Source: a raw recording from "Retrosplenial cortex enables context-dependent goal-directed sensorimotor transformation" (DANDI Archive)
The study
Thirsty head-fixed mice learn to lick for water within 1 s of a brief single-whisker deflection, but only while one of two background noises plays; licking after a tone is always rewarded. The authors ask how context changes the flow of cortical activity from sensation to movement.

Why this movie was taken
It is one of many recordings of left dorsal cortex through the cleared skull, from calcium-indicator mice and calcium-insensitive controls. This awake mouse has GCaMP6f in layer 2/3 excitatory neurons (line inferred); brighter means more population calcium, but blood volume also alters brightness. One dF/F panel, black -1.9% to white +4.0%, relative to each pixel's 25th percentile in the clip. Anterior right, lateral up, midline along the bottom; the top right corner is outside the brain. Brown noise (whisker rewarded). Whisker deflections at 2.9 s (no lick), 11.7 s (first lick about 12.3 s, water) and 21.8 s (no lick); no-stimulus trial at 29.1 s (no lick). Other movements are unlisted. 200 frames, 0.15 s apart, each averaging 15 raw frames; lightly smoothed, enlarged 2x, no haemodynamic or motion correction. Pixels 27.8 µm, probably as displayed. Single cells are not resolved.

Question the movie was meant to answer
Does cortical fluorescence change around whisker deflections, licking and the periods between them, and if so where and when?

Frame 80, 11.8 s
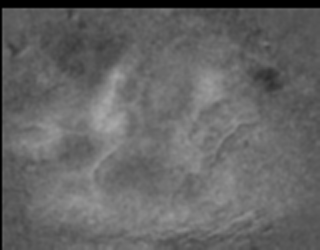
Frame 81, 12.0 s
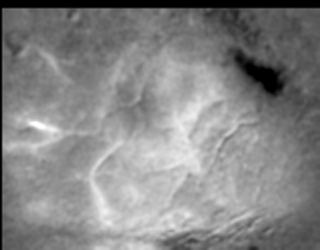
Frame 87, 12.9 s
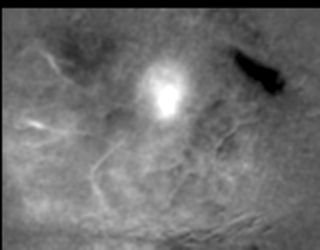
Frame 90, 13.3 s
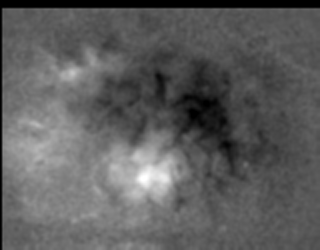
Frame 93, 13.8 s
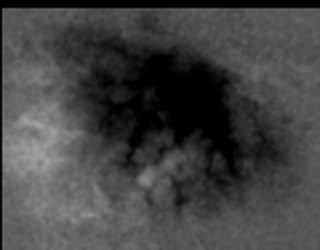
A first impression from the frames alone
A discrete cortical focus ignites about half a second after the first rewarded lick, as the wider surge collapses. Frames: the broad sensorimotor surge shrinks, then one smooth spot grows from 12.8 to 12.9 s, exceeds the display range and is gone by 13.3 s. Its smooth local shape differs from the vessel edges. According to the notes, the same spot follows the first rewarded lick in three trials of another recording from this mouse, including a tone trial. Inference: it reports a specific consummatory event (water on the mouth, snout contact or a swallow) rather than the whisker or lick initiation. It could inflate late 'whisker-context' signals if averaged over licked trials.

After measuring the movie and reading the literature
Late mouth-area cortical spot after a lick
In one mouse, a spot about 0.9 mm wide between the whisker and tongue areas of touch cortex stood out about half a second after the first lick in all four licked trials examined, most likely reflecting mouth or snout touch or movement, and the recordings cannot show whether receiving water matters.

The test that the interpretation needs cannot be run here: all four listed licks in this mouse were rewarded, so water cannot be separated from licking, and no lick-by-lick or video data are available. The claim kept is narrow: in one mouse, 4 of 4 licked trials show the same focus.

When the mouse licked, a broad sensorimotor surge rose and faded, leaving one smooth spot between the barrel field and the tongue-jaw area. From 12.45 to 12.9 s the spot climbed from 2.1% to the display ceiling while tongue-jaw cortex fell from 3.5% to 1.2%. It is about 0.9 mm wide in an unclipped frame. A second recording from this mouse shows it in two whisker trials and one tone trial, so whisker deflection is not needed. Centroids fall 0.51 to 0.65 s after first lick. Movement during two licked trials in a GFP mouse gives vessel edges and diffuse brightening but no spot at this site. A calcium origin is therefore likely, although the control is another animal and no haemodynamic correction was applied.

Several measurements weaken the story. In two of the four trials the raw signal peaks earlier, about 0.35-0.4 s after the lick and partly clipped; the focus stands out later mainly because its surroundings fall. Weaker foci near the site appear twice without a listed lick. Timing follows the end of brain movement as closely as it follows the first lick (SD 0.06 s for each at the lower thresholds), so a bout-end signal is equally allowed. At the fixed position, 0 of 4 licked trials in two other GCaMP mice show it; a shifted focus follows one of two unrewarded licks in RD039, a mouse with similar foci at other times.

The ordinary explanation is touch or movement reaching orofacial somatosensory cortex during the lick bout. The spot is roughly 1.0 mm anterior and 0.9 mm lateral of early whisker-evoked foci, against 1.4 and 0.4 mm for mapped tongue-jaw S1 in PMC6859494. The body part is inferred.

Averaging, smoothing and baseline subtraction could not create a transient 32-pixel spot, but they blur its timing, and clipping hides its peak. The source paper analyses the first 120 ms after stimuli, so it neither reports this focus nor is affected by it. Limited searches found no match, which does not prove absence. What remains new is small: the focus outlasting the surge in one mouse.

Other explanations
1. Water-specific, swallow or other consummatory signal (the reader's inference): about 8%. Needed test: rewarded versus unrewarded licks in RD056; cannot be run, because 4 of 4 listed licks were rewarded. For: all four followed water. Against, weakly: RD039 shows a focus near the region 0.55 s after 1 of 2 unrewarded licks, RD048 has no matching focus in 2 of 2 rewarded trials, and weaker same-site foci occur in RD056 with no listed lick.

2. End of movement or lick bout: about 17%. The centroid lies -0.01 to 0.14 s from the end of vessel-edge movement, SD 0.06 s at 40-50% threshold, as tight as from first lick (SD 0.06 s); at 60-70% threshold SD is 0.13-0.14 s. Needed test: video and every lick; not available.

3. Contrast from a falling, darkening surround: contributes, but about 8% as sole cause. For: in 2 of 4 trials the raw peak precedes the contrast peak. Against: absolute rises against a falling surround in 2 of 4.

4. Motion or stray light: about 2%. Against: smooth shape that persists as edges fade; GFP 0 of 2.

5. Fixed-latency whisker response: under 2%. Tone trial shows it. Centroid SD from stimulus 0.17 s versus 0.06 s from lick, but n=4 with one long reaction time, so not decisive; contrast-peak times hardly differ (SD 0.12 versus 0.11 s).

6. Forepaw: unlikely; the paper places it medial of C2.

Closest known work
Nearest: PMC6859494 (opened). Widefield GCaMP6f maps of tongue-jaw S1 by vibration, 3.8 mm lateral and 0.0 mm from bregma, C2 at 3.4 lateral and 1.4 posterior. Same: method and orofacial S1. Differs: light anaesthesia, passive touch. Left as new: only that, in one mouse, a focus near this region outlasts the lick-related surge by about 0.3 s.

PMC8285666 (opened): widefield whisker-to-lick task; brief orofacial suppression, then broad excitation; tdTomato controls. Differs: no isolated post-lick focus in passages read.

PMC7332290 (opened): mesoscale GCaMP with cued licking and a reward-lick peak. Differs: no such focus in passages read.

PMC13313688 (opened): source, restricted to 120 ms.

PMC9075950 (abstract in search only): cerebellar ramping before lick-bout termination; relevant to rival 2.

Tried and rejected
Motion artefact: rejected. Spared island in darkening: rejected as sole cause, but it shapes apparent timing in 2 of 4 trials. Clipping as the source of the disc: rejected, frame 88 is unclipped. Processing: subtracting each pixel's 25th percentile is a fixed offset and cannot make a transient; 15-frame averaging blurs timing to 0.15 s and hides single-lick rhythm; 0.8 px smoothing is far smaller than a 32 px spot; display clipping hides the peak (inference from the record). The excerpt is short, so four events may not represent the session. Lick versus stimulus locking: undecided. Lick versus movement-end locking: undecided. Same-site exclusivity: not upheld fully, two weaker unlisted foci in the second movie. Main-movie box peak at 29.25 s: a different focus 38 px away. Cross-mouse repeat: not supported at the fixed disc, 0 of 4; RD039 and RD048 show foci near the region at other times. Vessel registration between the two RD056 movies gave a sub-pixel shift with high error, 0.84.

